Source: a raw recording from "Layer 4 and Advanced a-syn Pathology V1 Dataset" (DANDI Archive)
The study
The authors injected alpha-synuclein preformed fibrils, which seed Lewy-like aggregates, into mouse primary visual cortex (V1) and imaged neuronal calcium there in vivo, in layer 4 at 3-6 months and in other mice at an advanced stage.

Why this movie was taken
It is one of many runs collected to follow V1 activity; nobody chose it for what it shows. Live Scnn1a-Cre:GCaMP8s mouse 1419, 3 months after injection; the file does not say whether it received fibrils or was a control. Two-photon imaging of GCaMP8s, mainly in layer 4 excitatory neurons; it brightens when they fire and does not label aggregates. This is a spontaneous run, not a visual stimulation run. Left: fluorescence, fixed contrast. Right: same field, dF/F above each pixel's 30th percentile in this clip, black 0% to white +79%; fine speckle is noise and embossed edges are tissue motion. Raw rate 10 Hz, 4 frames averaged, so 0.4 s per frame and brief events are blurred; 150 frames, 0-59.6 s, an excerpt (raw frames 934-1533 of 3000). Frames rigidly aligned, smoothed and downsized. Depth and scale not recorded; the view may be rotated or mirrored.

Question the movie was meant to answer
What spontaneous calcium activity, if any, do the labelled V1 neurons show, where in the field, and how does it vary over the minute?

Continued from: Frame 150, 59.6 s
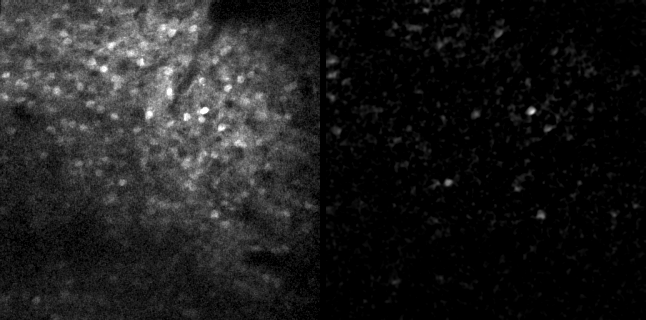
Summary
The labelled cells are mainly layer 4 excitatory neurons, which generally receive thalamic and local cortical input under inhibitory restraint. Spikes admit calcium, which brightens GCaMP8s until it is cleared. Over the minute, small, changing sets of scattered neurons fired while most stayed near baseline. Several signals lasted seconds, far longer than the median GCaMP8s half-decay of 0.14 s after a visual response in other work (PMC10060165), so they probably reflect repeated spiking. A far-side neuron and a marginal one dominated at 16.8-17.6 s. A lower-crowd neuron, a paired crowd soma and a cell beside the lower gap overlapped around 32-34.4 s. One strong population rise, at 40.8-41.6 s, lifted crowd neuropil by up to 21-31% and the number of clearly active spots from about 5 to 30. By 42.4 s most of it had ebbed, but several cells continued for seconds. Lulls came near 7-8, 12, 21-22, 46-47 and 56.4-58.4 s, perhaps when shared drive or arousal fell. A close-pair soma was strongest at 59.6 s.

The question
The movie answers this partly. Spontaneous activity is clear: compact somata rise well above baseline at 0.0, 16.8, 34.4, 42.0 and 59.6 s. It is sparse and spread through the crowd, its sparse margin and the cells beside the gaps, and the active set keeps changing while some cells return. Neuropil rises are mostly weak and brief; the exception at 40.8-41.6 s is too large to be tissue motion, since comparable shifts elsewhere brought little brightening, yet most cells still did not join strongly. Averaging hides spike times and firing order, and focus shifts may explain part of the weaker broad changes, so fine synchrony remains uncertain. The movie cannot show whether fibrils, aggregates or arousal shape this activity.

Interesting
1. The same neurons return in long bouts. The brightest opening marginal neuron is active at 0-9 and again from 39.6 s; the paired crowd soma near 2-5, 18-20 and 24-38 s; the lower-gap rim cell at 14-16, 26-37 and 49-56 s. They may be more excitable or share recurring input. Confidence is high for recurrence, low for shared input. Trace all somata across the full run and compare coactivity with time-shuffled data.

2. The marginal neuron fires strongly at 57.6 s while neuropil is nearly silent, so its activity may be partly uncoupled from local drive. Confidence is moderate, because the late field-wide dimming could include bleaching or focus drift. Subtract neuropil, check a calcium-independent reference channel, and record its membrane potential.

3. At 41.6-42.4 s several somata stay high or rise as neuropil falls. A brief shared input may trigger bouts that cell-specific properties prolong. Confidence is moderate that the population rise is real, but low for the trigger, from one event. Slight tissue displacement accompanies it, so the animal may have moved. Average many neuropil rises, with pupil and running recorded and fast volumetric imaging to exclude focus changes.

